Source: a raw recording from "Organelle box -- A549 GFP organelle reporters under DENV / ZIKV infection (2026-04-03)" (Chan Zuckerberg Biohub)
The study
Live human A549 lung adenocarcinoma cells, each well carrying one of six GFP-tagged organelle markers, were imaged in 3D on a spinning-disk confocal every 6 h, either uninfected (two replicate wells) or infected with Dengue or Zika virus. The record states no specific hypothesis.

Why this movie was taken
It is one of 9 Zika fields (well D6) filmed with this marker, in a collection that allows an organelle marker to be compared across conditions; nobody chose it for what it shows. Left: GFP-tagged MAP1LC3B, a marker for autophagosomes, as a maximum projection that may not span the whole cell depth (gamma 0.7, fixed contrast; the brightest parts can saturate). Right: label-free phase, one plane. No channel reports which cells are infected. There are 4 frames, at 0, 6, 12 and 18 h after the first; filming began a few hours after virus was added, dose not given. Scale 0.352 µm per pixel. Cells can move, divide or detach unseen between frames. Bleaching, drift and focus are uncorrected, and fields of one well may overlap and are not independent replicates.

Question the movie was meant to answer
In a well given Zika virus, do the LC3B signal and its distribution, and the cells' shape and number, change over 18 h, and if so, how?

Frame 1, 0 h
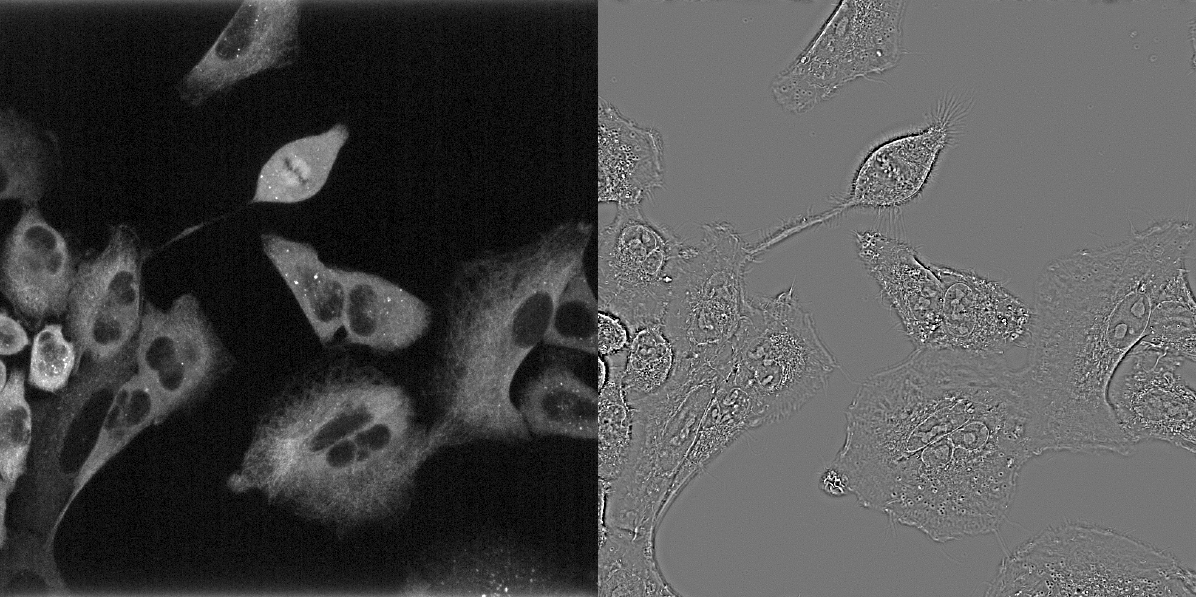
These A549 cells carry GFP-LC3B, which normally sits soluble in the cytosol (LC3B-I) until autophagy couples it to lipid. The lipidated form coats forming autophagosomes, which show up as puncta and are lost when they fuse with lysosomes. A punctum count therefore reflects the balance between formation and clearance, not flux alone. In other work, flaviviruses such as Zika rebuild ER membranes for replication and engage autophagy. This series asks whether LC3B and the cells change over 18 h, although nothing here identifies which cells are infected.

At this point autophagosome load looks low. Most cells hold LC3B diffusely in the cytoplasm, with darker nuclei and only a few puncta, while a small compact cell in the crowded cluster has brighter cytoplasm and a group of puncta. In the widely spread cells LC3B forms a fine fibrous mesh, probably from its known binding to microtubules. One cell is dividing: its chromosomes form a dark plate flanked by LC3B-rich areas, probably the spindle, and it stays anchored by retraction fibres and a long process reaching the cluster. Several cells have lobed or multiple nuclei, which need not be viral. Most cells are flat and attached, without widespread damage.

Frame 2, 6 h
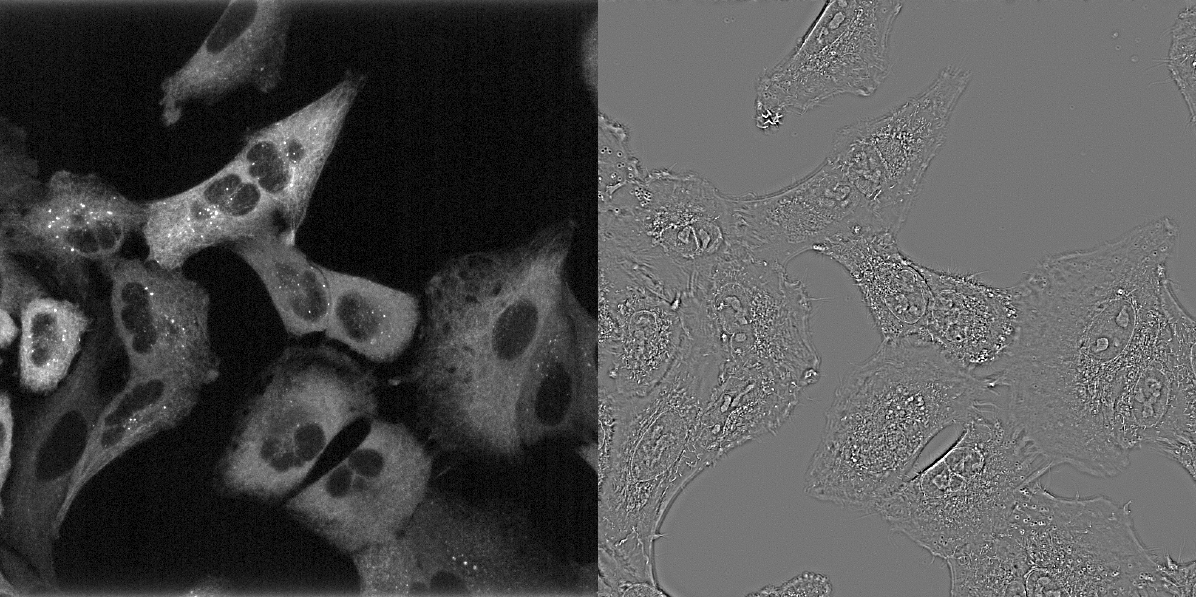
Autophagosome load has risen, but only in some cells. Two cells in the crowded cluster, nearly free of bright puncta at 0 h, now carry about ten each, while the brightest puncta of the middle pair have faded. Counted over all cells, puncta per area are unchanged and only the brightest ones are more frequent. More puncta could mean faster formation or slower fusion with lysosomes. Zika may contribute, but so could crowding, nutrient use or the cell cycle, and infected cells cannot be identified here.

The dividing cell has left mitosis and spread into a bright body with two lobed nuclei. It is either two daughters pressed together or one cell after failed cytokinesis, since no clear boundary separates them. On the outer side of each nucleus sits a small round LC3B-poor body, a micronucleus or an organelle-packed zone, with puncta clustered at one of them.

The large multinucleate-looking cell below was probably two apposed cells, because a straight phase edge already ran between its nuclei; they have now parted across a gap. One keeps its lobed nucleus. The other's smooth, elongated nucleus is replaced by a lobed group around a patch of intermediate LC3B. Zika's ER-built replication compartment dents nuclei in this way in other cells [PMC8699624], but A549 nuclei are also irregular without virus.

The fibrous LC3B mesh has smoothed out in this pair but persists in the spread cell opposite. The compact bright cell has flattened to about twice its area. Cells remain attached, without widespread death.

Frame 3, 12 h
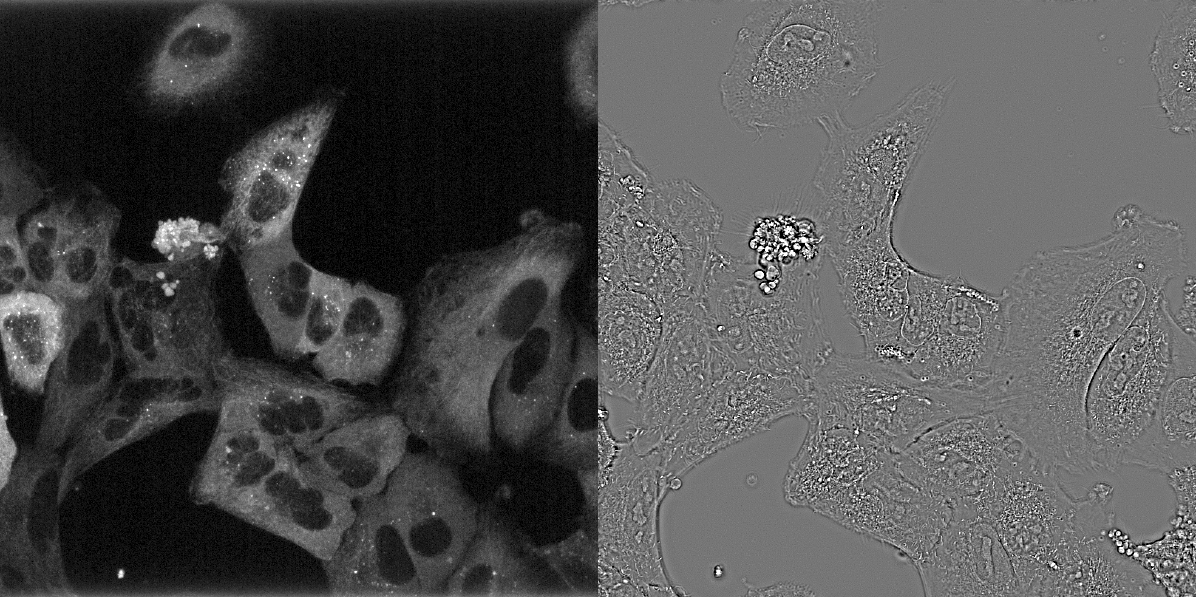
At least one cell has died, while others have become more numerous. Where one half of the bright post-mitotic body lay, there is now a shrunken cluster of blebs, strongly phase-contrasted and LC3B-bright, with fragments on the adjacent cell. This looks like apoptosis; the brightness is probably condensed cytoplasm, not autophagosomes. The other half survives with its own nucleus, small round body and puncta, which favours two daughters over failed cytokinesis. A faulty mitosis could explain the death as well as Zika could, but neither is shown. A second granular mass with blebs at its edge has appeared at the field margin over cells of ordinary LC3B signal; it may be another dying cell.

The middle pair is now three cells, and the two cells that were separated by the straight gap are now a packed group of three or four, through division or inward migration. Several of their nuclei are lobed or deeply cleft.

Autophagosome load has not risen uniformly: the clustered cells that gained puncta by 6 h have lost most of the bright ones, while the surviving daughter and the compact bright cell keep many and the middle and packed groups have gained some. Formation and clearance therefore probably shift cell by cell, with no change in puncta per area over the whole field. The LC3B mesh in the large spread cell is much as it was at 6 h.

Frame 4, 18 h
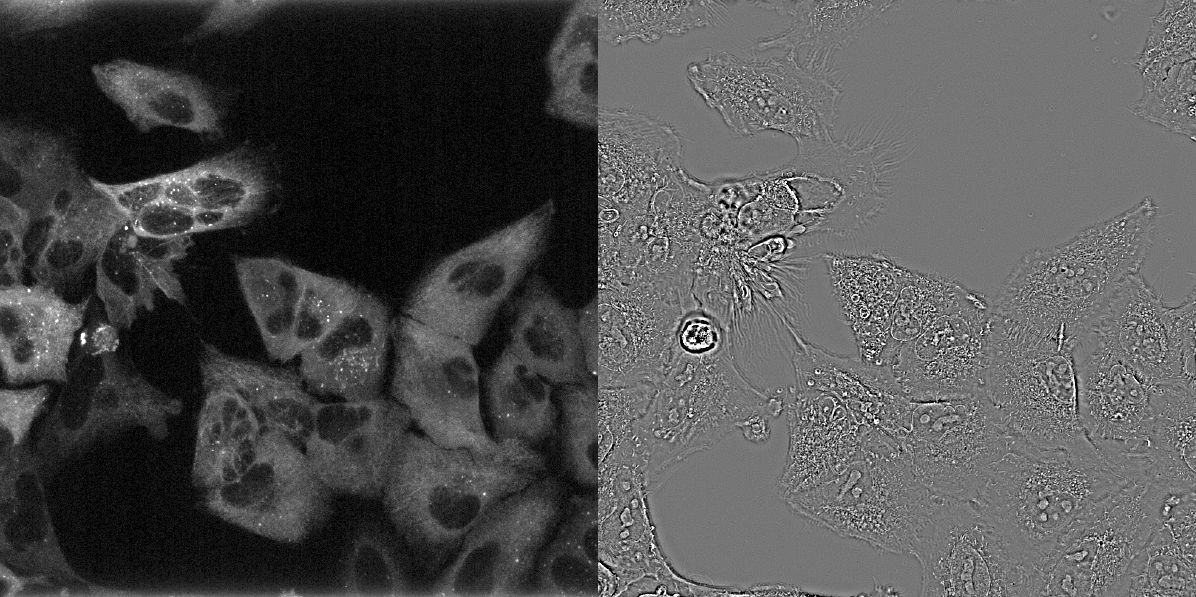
Cells are pulling apart and rounding up on the cluster side, and LC3B-excluding compartments have become conspicuous. The surviving bright daughter has probably left the middle group and now abuts the cluster, though the 6 h gap leaves its identity uncertain. Strands of LC3B-rich cytoplasm with puncta divide it into several dark compartments. One, about 18 by 11 µm, is smooth inside and sharply outlined in phase, so it is probably a vacuole; its granular neighbour may be the nucleus. In the packed group, another cell has its centre subdivided into many small LC3B-poor compartments, and several neighbours have lobed nuclei. In other work Zika causes ER-derived vacuoles [PMC6971992] and a large ER-built compartment that distorts the nucleus [PMC8699624]; irregular A549 nuclei or stress before death could look similar.

Below the bright cell, the flat cell that carried apoptotic fragments has retracted into ragged lobes on retraction fibres. The blebbed corpse is gone from its place, and a round, granular body now lies beside the compact bright cell, either its remnant or a new death.

The compact cell keeps many puncta, and one middle-group cell has gained a perinuclear cluster; most others hold diffuse LC3B. On the opposite side, smaller cells replace the large spread pair, by division or migration. Over 18 h, autophagosome load changed in individual cells without a field-wide rise, and death stayed sporadic, so no effect can be assigned to Zika from this field alone.

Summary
LC3B is mostly soluble until autophagy couples it to lipid on forming autophagosomes, so puncta reflect the balance between their formation and their clearance in lysosomes. At 0 h most A549 cells held LC3B diffusely, with few puncta; spread cells showed a fibrous mesh, probably LC3B bound to microtubules, and one bright cell was in mitosis. By 6 h several clustered cells had gained puncta, while the brightest puncta of the middle pair had faded. The mitotic cell had become a flattened body with two lobed nuclei, and two apposed cells had parted, one of them now with a lobed nucleus. By 12 h one half of the post-mitotic body had apparently died as an apoptosis-like cluster of blebs, the clustered cells had lost most bright puncta, and the middle and lower groups held more cells. By 18 h a bright cell, probably the surviving half, contained a vacuole-like space and other dark compartments, a second cell had a finely subdivided centre, and the neighbour that had carried the apoptotic fragments had retracted. Elsewhere cells stayed attached, many of them smaller and more crowded. Autophagosome load thus shifted cell by cell, without field-wide accumulation.

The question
Partly answered. LC3B distribution does change: puncta rise in some clustered cells from 0 to 6 h, fall there by 12 h, and are concentrated in a few cells at 18 h. Over the whole field their density stays at about 10 to 12 per 1000 µm²; only the brightest become more frequent, from about 2 to 3, mostly by 6 h. Three uninfected fields gave about 10 to 23 and two other Zika fields about 9 to 21, so there is no Zika-specific rise in puncta. Shape changes more: cells crowd, some retract, and lobed or subdivided LC3B-poor regions are conspicuous at 18 h. By eye these are commoner in the three Zika fields than in the uninfected ones, but an automated shape measure did not separate them and uninfected cells show some too. Cells cover 49% of the field at 0 h and about 62% at 12 and 18 h, while the uninfected fields were still filling; more cells occupy this field at the end, through division or migration, despite sporadic death. None of this can be assigned to Zika: infection is unmarked, only a few fields were compared, all the Zika ones from one well, filming began after virus addition, and puncta counts do not measure flux. Six-hour gaps also leave cell identities uncertain.

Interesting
First, the mitotic cell's likely progeny had lobed nuclei at 6 h, and one half apparently died by 12 h. The plate at 0 h looked bipolar, so faulty segregation is only a guess. Reports on Zika differ: more multipolar spindles in HeLa and other cells [PMC5303270], or normal bipolar ones in the few mitoses seen [PMC8699624]. I am moderately sure of the sequence, not of the cause. Frequent imaging with a histone marker and viral-antigen staining, against uninfected cells, would test it.

Second, the LC3B-excluding regions could be nuclear lobes, ER-derived vacuoles, or an ER-packed replication compartment pressing on the nucleus. The last occupied 79% of infected cells by 24 h in one study, with bean-shaped nuclei [PMC8699624], and Zika replication vesicles also gather on one side of the nucleus in A549 cells [PMC13288479]. The smooth space at 18 h is probably a vacuole; I am unsure of the others. DNA and ER dyes with viral double-stranded RNA staining would separate these. If the LC3B edging of the vacuole is lipidated onto a single membrane, cells lacking ATG16L1's WD40 domain should often lose it [PMC11361636].

Third, bright cells often seem to carry the most puncta here (the compact cell, the post-mitotic body), which could mean easier detection, aggregation or higher autophagy. The link is weak: in an uninfected field the brightest cell has few puncta and dim neighbours have many. A lipidation-defective G120A mutant, and bafilomycin with a tandem RFP-GFP-LC3B reporter, would test it.

